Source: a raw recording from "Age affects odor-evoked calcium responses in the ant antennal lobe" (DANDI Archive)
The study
The authors image odour-evoked calcium signals in the antennal lobe of living clonal raider ants (Ooceraea biroi) and ask whether odour coding differs between young, nurse-like ants (about two weeks old) and older, forager-like ants (about two months old). Ants receive five general odorants, two alarm pheromones or paraffin oil solvent; odours are at 3% or 48%.

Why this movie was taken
It is one of many recordings in that collection, not chosen for what it shows. A 15-day-old worker (line B; ie1-DsRed, ObirOrco-QF2, 15xQUAS-GCaMP6s) is given 3% 4-methyl-3-heptanone, an alarm pheromone, triggered from 2.4 to 7.4 s. GCaMP6s reports calcium in Orco-positive olfactory sensory axons in the glomeruli. Two-photon, right lobe; stated orientation up lateral, right anterior, but the picture may be rotated or mirrored. Top: mean of 4 planes 25-70 µm deep; bottom: 4 planes 85-130 µm. Left: fluorescence, contrast set separately per row; right: dF/F against the first 3 volumes (dark grey no change, brighter a rise, black a fall). 40 frames, 1.21 s apart, 0-47.18 s; 0.385 µm per pixel. Only 8 of 33 planes are used, so glomeruli elsewhere are missed. Planes are aligned in x and y only; depth shifts can cause flicker or mottling, and bleaching slow dimming.

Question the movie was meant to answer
Does calcium in the glomeruli change around the odour delivery, and if so where, when and for how long?

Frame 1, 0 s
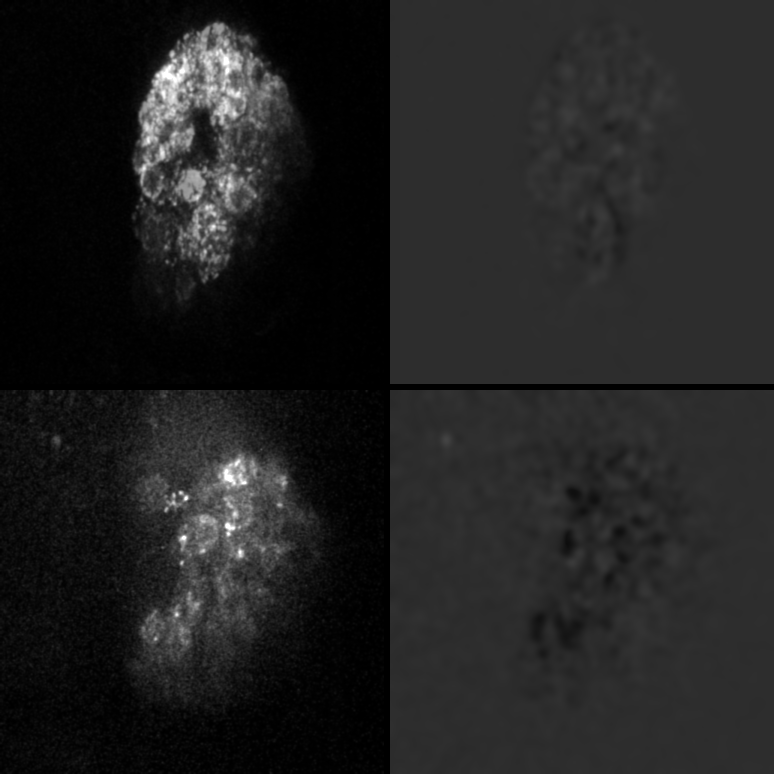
The antennal lobe is at rest, before odour reaches the antenna. Olfactory sensory neurons there express an odorant receptor with the co-receptor Orco, and axons carrying the same receptor are generally thought to converge on one glomerulus, where they contact projection neurons and local interneurons. Clonal raider ants have roughly 500 glomeruli. When odour opens the receptor channels, spikes travel to the axon terminals, calcium enters and GCaMP6s brightens, so this recording reads the lobe's input rather than its output.

Resting GCaMP6s already outlines the anatomy: the shallower planes show tightly packed glomeruli around a dark gap with few labelled axons, and several glomeruli, shallow and deep, are brighter at the rim, as expected if terminals concentrate in the outer shell. Brightness here reflects indicator amount and axon density as well as calcium, so bright glomeruli need not be active.

No glomerulus stands out in dF/F. The deeper planes have small dark patches, but this volume is part of its own baseline, and slight depth movement is likelier than inhibition. The test is whether 4-methyl-3-heptanone recruits few glomeruli or many; earlier work in this species found that alarm pheromones activate only a few.

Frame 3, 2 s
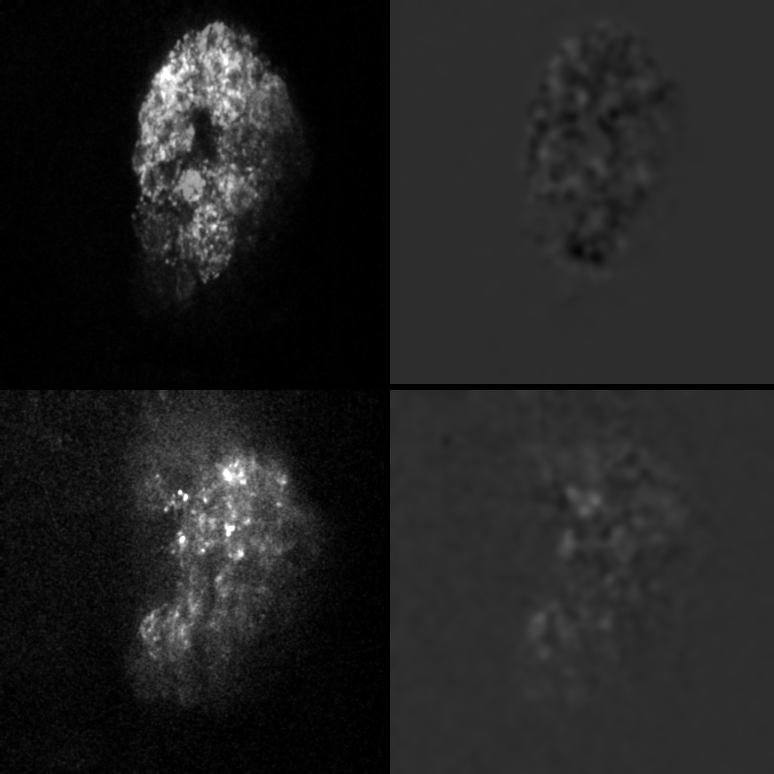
The sensory axons still show no odour response; what changed is probably which slice of the lobe is being sampled. Between 1 and 2 s several glomeruli lose their bright-rimmed outline, clearest in one deep glomerulus and in two shallow ones flanking a bright, evenly filled one, while different axon puncta appear beside them. Terminals cannot rearrange in a second, so the living brain probably moved slightly in depth, perhaps through muscle contraction or haemolymph pressure.

The dF/F pattern fits this: rises and falls lie side by side within the shallow glomeruli, and the faint deep rises fall largely where 0 s was dark. All three volumes so far make up the baseline, so a spot low in one must be higher in another.

Odour is triggered only about now and still has to travel to the antenna. A convincing calcium response should therefore fill a whole glomerulus, exceed this mottling and last several volumes.

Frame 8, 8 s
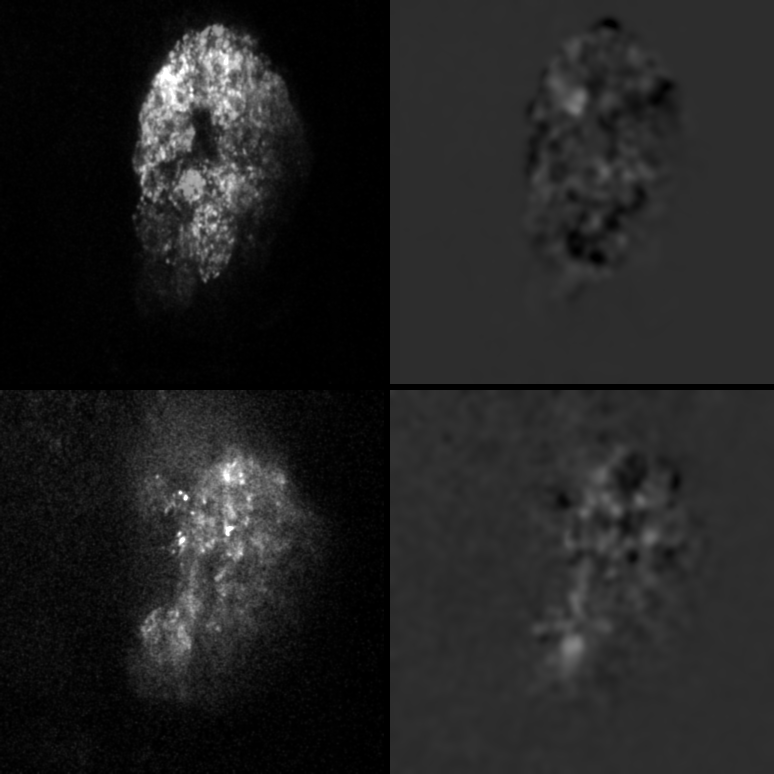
The alarm pheromone has probably begun to drive two small sets of sensory axon terminals, though depth movement is not excluded. In the deeper planes, a compact patch beside the bright-rimmed glomerulus appears faintly at 6 s and strengthens through 7 and 8 s to nearly 40% at its centre. The rimmed glomerulus itself stays within about 10% of rest, so the patch is probably a separate neighbour. In the shallow planes, a patch beside the dark gap emerges slightly earlier, at about 5 s, and climbs to about 30% by 8 s. This steady growth, starting a few seconds after the trigger, is what odour travel, continuing spikes and slow GCaMP6s kinetics would produce as calcium accumulates in terminals.

Most of the lobe shows no such rise. The dark patches at one end of the shallow lobe began by 2 s, so drift explains them better than inhibition. At 8 s, paired rises and falls among the deep puncta and a brightening axon strand probably reflect further movement. Decay of both patches after odour ends would support a real response.

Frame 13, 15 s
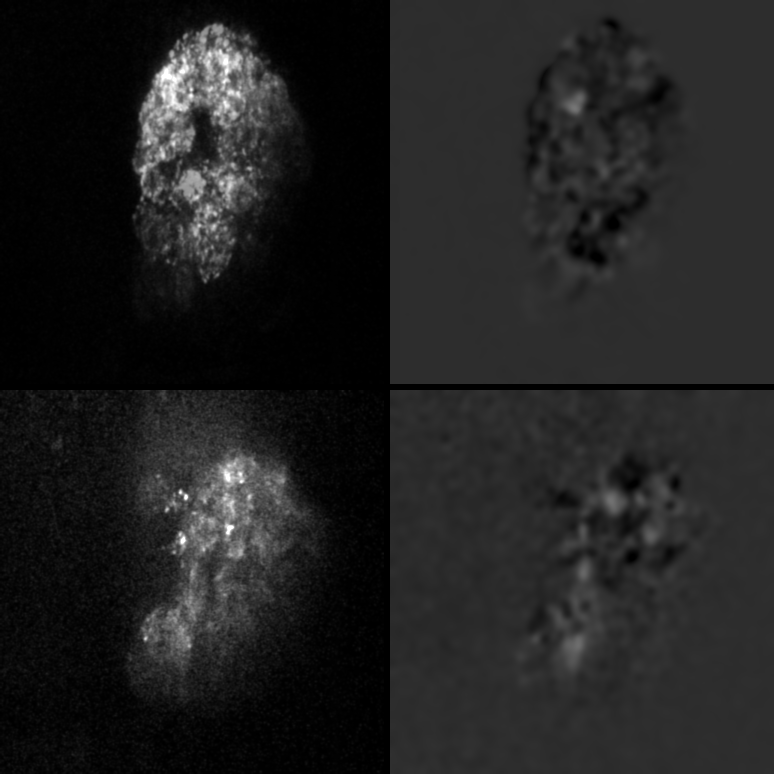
The sensory terminals of the deep patch pass their probable odour-evoked calcium peak and begin to recover. Their rise is strongest at 10 to 11 s, close to 50% at its centre and about 3 s after the trigger ends, then falls to about 30% by 15 s. A rise over a few volumes followed by a slower fall, in one fixed place, fits a real response better than random movement. The active area is compact, about 11 µm across, and the bright-rimmed glomerulus beside it is back at rest by 15 s, which supports a separate, smaller glomerulus. Lingering odour, slow calcium clearance and slow GCaMP6s unbinding could all stretch the tail; the movie cannot separate them.

The patch beside the shallow dark gap follows a similar course. It peaks near 10 s at about a third above rest, dips to 20% for one volume at 12 s, then holds near 25% from 13 to 15 s. The dip is probably movement, but the shared peak and slow fall make this a second plausible response.

A spot among the upper deep puncta is nearly as strong as the deep patch and also weakens by 15 s, but it borders a stable fall, so displacement is likelier. Most sampled glomeruli remain unrecruited.

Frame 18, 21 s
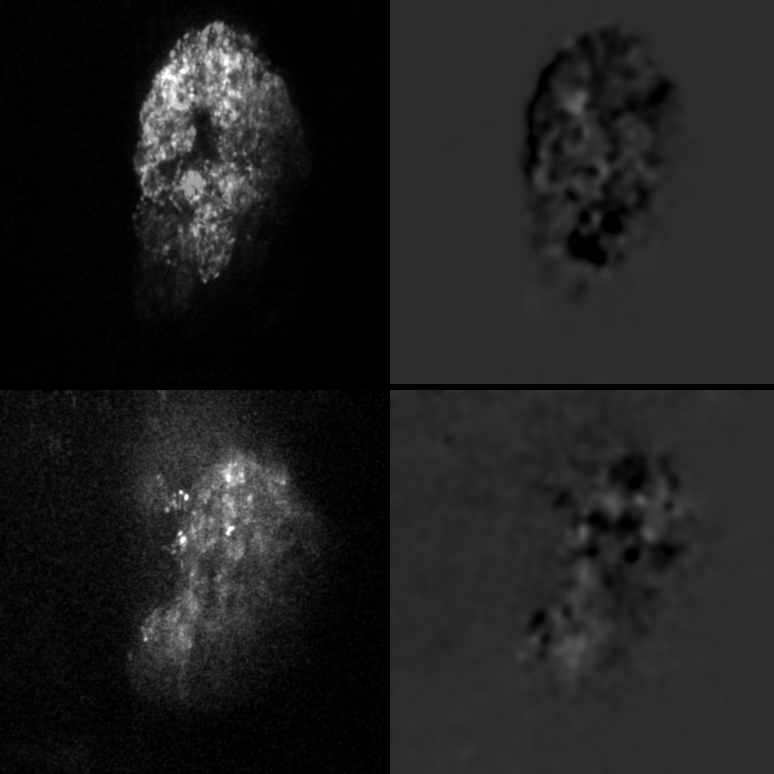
The sensory terminals of the deep patch are returning towards rest, slowly and unevenly. Their rise stays near 30% from 15 to 18 s, weakens at 19 s and is below 20% and diffuse by 21 s. A tail more than 10 s past the trigger is probably too long for GCaMP6s unbinding alone. Odour lingering at the antenna or continued firing could sustain it, but depth drift could also shape it: a small upturn at 18 s comes as the lobe's outlines shift, and falls deepen in the neighbouring rimmed glomerulus.

Movement clearly contributes elsewhere: mottling spreads across the shallow glomeruli at 18 to 19 s and partly subsides by 21 s, too scattered to be inhibition of particular receptor classes. The patch beside the shallow gap also declines, from about 25% at 16 to 18 s to below 20% at 19 to 21 s, in step with the deep patch. That shared decay after odour is what two responding sets of terminals would show. No additional whole glomerulus is recruited.

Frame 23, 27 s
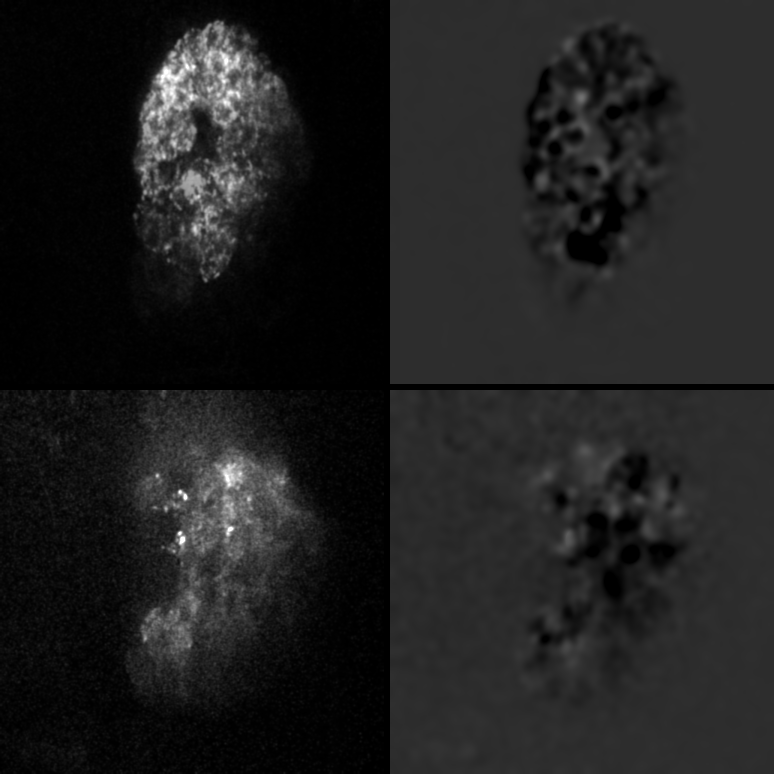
The sensory terminals of the deep patch are close to their starting level, but their last decline cannot be credited to calcium clearance alone. Their weak rise lingers through about 24 s, then nearly disappears at 25 to 27 s, just as the rimmed glomerulus beside them regains a more distinct outline. That change in anatomy suggests a shift in the depth sampled, so the long tail may have been partly movement, and the true end of the response remains uncertain. The patch beside the shallow gap keeps a residue of about 10%.

The same shift probably explains the rest of the lobe. Mottling in the shallow glomeruli strengthens at 23 s, eases at 24 s and returns sharply by 25 to 27 s, too abruptly and patchily for bleaching. Falls deepen among the deep axons while a faint rise appears along their upper margin. Receptor-specific inhibition is possible but less likely, since shallow and deep planes change together. No new glomerulus joins the response.

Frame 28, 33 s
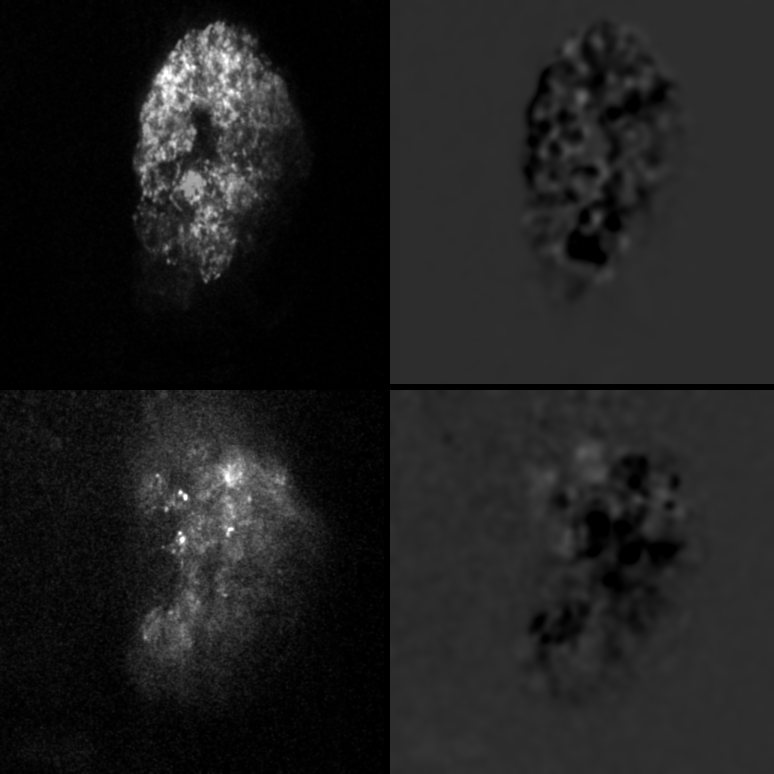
The probable odour-evoked calcium in the deep patch of sensory terminals can no longer be told apart from background. A trace of the rise remains at 28 to 29 s and is almost gone from 30 s, while the falls in the neighbouring rimmed glomerulus merge into a broader dark band that persists to 33 s. Terminals could drop below baseline if firing were suppressed after the odour or if local interneurons inhibited them presynaptically, but a patchy loss within one glomerulus fits a lasting depth shift better, with bleaching perhaps adding to it. The patch beside the shallow gap has also sunk below 10%.

The rest of the lobe supports that reading. The falls among the deep axons keep nearly the same positions throughout, as if the brain has settled at a new depth, while shallow mottling eases after 30 s. The rise along the upper deep margin strengthens at 30 s, weakens at 31 s and partly returns, over 20 s after the odour trigger ended, so it is a poor candidate for a delayed response.

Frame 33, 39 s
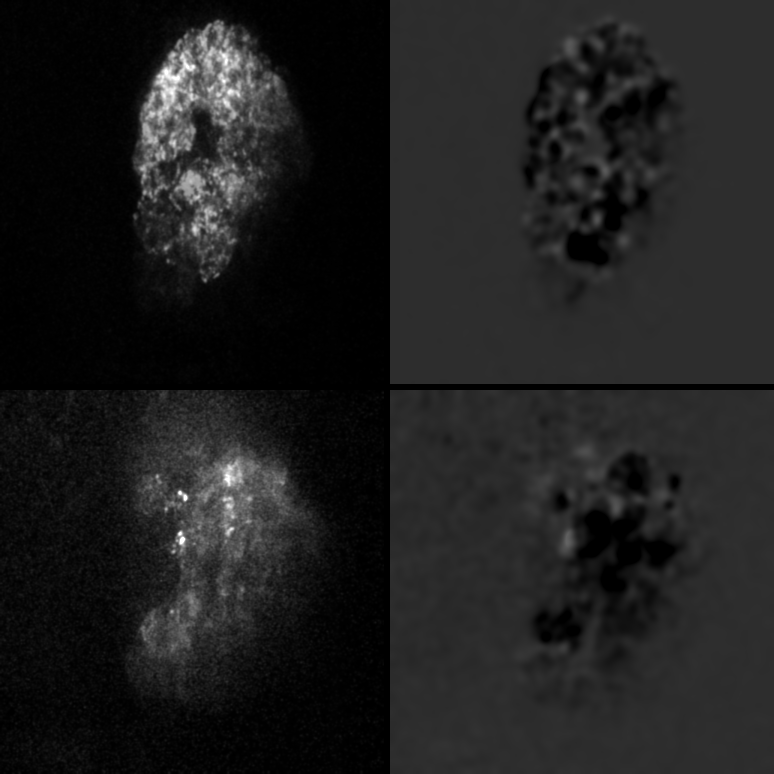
The sensory terminals show no renewed odour response, and the lobe seems to have settled in a different position from the one it held during the baseline. The falls among the deep axons keep almost the same positions from 33 to 39 s, and the shallow pattern barely changes. Receptor classes held below their resting firing could also give stable falls, but shallow and deep planes have both kept a mosaic of small rises and falls, which fits displaced tissue better.

In the large deep glomerulus, the dark band draws into a compact patch by 36 to 39 s as the bright rim becomes clearer, and a thin rise appears alongside it. The planes are probably cutting its terminal-rich shell differently and catching a neighbouring axon bundle. A small rise beside the deep puncta waxes and wanes against the strongest fall, and the upper-margin rise also fluctuates; neither behaves like a delayed pheromone response.

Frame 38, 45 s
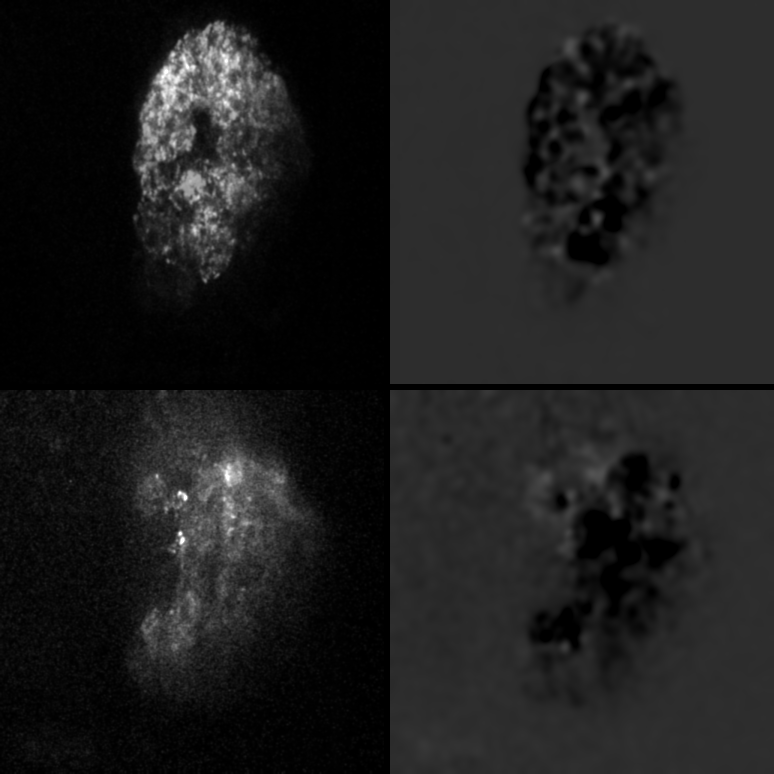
The sensory axons remain without a renewed pheromone response, about 37 s after the odour trigger ended, and the lobe keeps its displaced position. The falls among the deep axons and the shallow mosaic hold their places but spread by more than a third between 40 and 45 s as both depths dim slightly together. Gradual dimming across receptor classes fits bleaching added to a lasting shift, and the lack of recovery argues against brief inhibition after the odour.

Small depth movements probably continue. In the rimmed deep glomerulus, the fall changes little to 41 s and then spreads toward the neighbouring axons by 45 s, as the glomerulus looks more divided. A small glomerulus beside the upper deep puncta shows a clearer outline at 45 s, with a faint rise around it, so the planes are probably cutting more of its terminal-rich shell. The rise beside the lower puncta fades. The thin rise I attributed at 39 s to an axon bundle comes and goes, so that identification is weak.

Neither early patch brightens again; both are now at or below their starting level.

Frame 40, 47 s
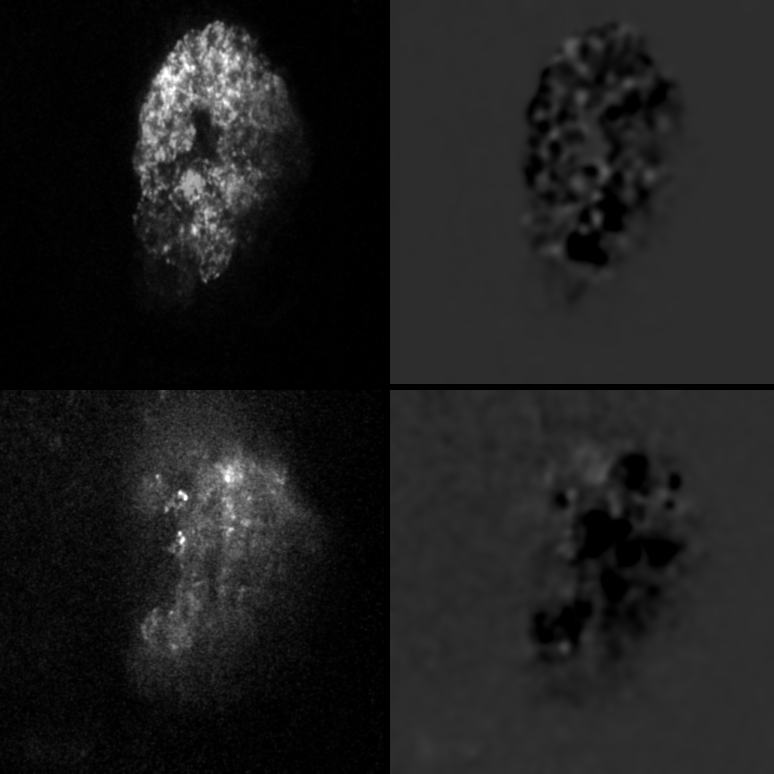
The sensory axons end the recording without a renewed pheromone response, and the lobe has not returned to its baseline position. The faint rise around the small glomerulus beside the upper deep puncta fades by 46 to 47 s as its outline blurs, supporting a change in the cut through its shell rather than calcium entry. The upper-margin rise sharpens at 46 s and spreads out again by 47 s, within its usual flicker. The main deep falls and the shallow mosaic hold.

For the question asked, a compact deep patch about 11 µm across, beside the bright-rimmed glomerulus, probably responded: calcium rose from about 6 s, peaked at 10 to 11 s near 50%, and took about 9 s to lose half of that. Its size suits one small glomerulus, so it largely meets the test I set at 2 s. A weaker shallow patch beside the dark gap rose from 5 s and shared the peak and slow fall. Two other young ants given this odour brighten at a matching deep place and time, which argues against movement as the whole cause. Such sparse input would fit earlier alarm-pheromone work, but few planes are sampled, and a second trial in this ant showed only a weak, diffuse rise there.

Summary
Olfactory sensory axons carry antennal odour signals into glomeruli, where spikes admit calcium and GCaMP6s brightens. At rest (0 s), many glomeruli were outlined by brighter rims, probably terminal-rich shells. Between 1 and 2 s, before odour could act, several outlines changed faster than axons can rearrange, so the brain probably moved in depth.

After the pheromone trigger (2.4 to 7.4 s), a compact patch of terminals about 11 µm across, beside the bright-rimmed deep glomerulus, brightened from about 6 s and peaked at 10 to 11 s, near 50% at its centre. It still stood near 30% at 15 to 18 s and was almost gone by 27 to 30 s. Some of this tail may be movement. A second patch, beside the shallow dark gap, rose from 5 s, peaked near 10 s at about a third above rest, dipped for one volume at 12 s and declined over a similar time.

Mottling and falls spread later, especially by 27 s, and largely held to 47 s, while both depths dimmed by about 13 to 17% overall. Lasting displacement with bleaching explains this better than inhibition. No terminals showed a convincing delayed response.

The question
Probably yes, in a few places. Calcium rose in one compact deep patch, likely a small glomerulus next to the rimmed one: absent at 0 s, faint at 6 s, clear at 8 s, strongest at 10 to 11 s, half that by about 19 s, near background by 27 s. Two other young ants given the same odour brighten at a matching place and time (about 50 and 80%), and an ant given ethanol does not, so movement is unlikely to be the whole cause. A second trial in this ant showed only a weak, diffuse rise there, from a deep lobe that began brighter and dimmed throughout, so the response was not repeated cleanly. The shallow patch has a similar time course but is weaker and nearer the mottling. The end of either response cannot be timed exactly, because outlines also changed. Most sampled glomeruli showed no convincing response, whereas 3-hexanone in this same ant raised calcium across most of the deep planes. That contrast fits sparse alarm-pheromone coding, but unsampled planes, drift and the lack of a solvent trial here prevent a firm count.

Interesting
1. The deep patch (8 to 11 s) lies beside the rimmed glomerulus, which barely changed, so two neighbouring receptor classes probably differ sharply in their response. A local subset of one glomerulus's terminals is the alternative. Repeated trials, single-plane analysis and synaptic staining of the same brain would distinguish them.

2. One bright shallow glomerulus looks evenly filled, whereas neighbours at 0 s are rimmed, and it barely changes throughout. Its axons may penetrate the core or express more indicator, but its unusually flat, low-noise signal suggests detector saturation in part of the stack, which could also hide a calcium rise. Re-imaging at lower laser power, and staining for sensory terminals and projection-neuron dendrites, would tell.

3. Very bright puncta beside the deep glomeruli persist to 47 s, with small rearrangements. They could be axon varicosities, bundles cut end-on or indicator aggregates; confidence is low. High-resolution stacks, electron microscopy and antennal nerve stimulation would show whether they belong to axons and carry calcium signals.

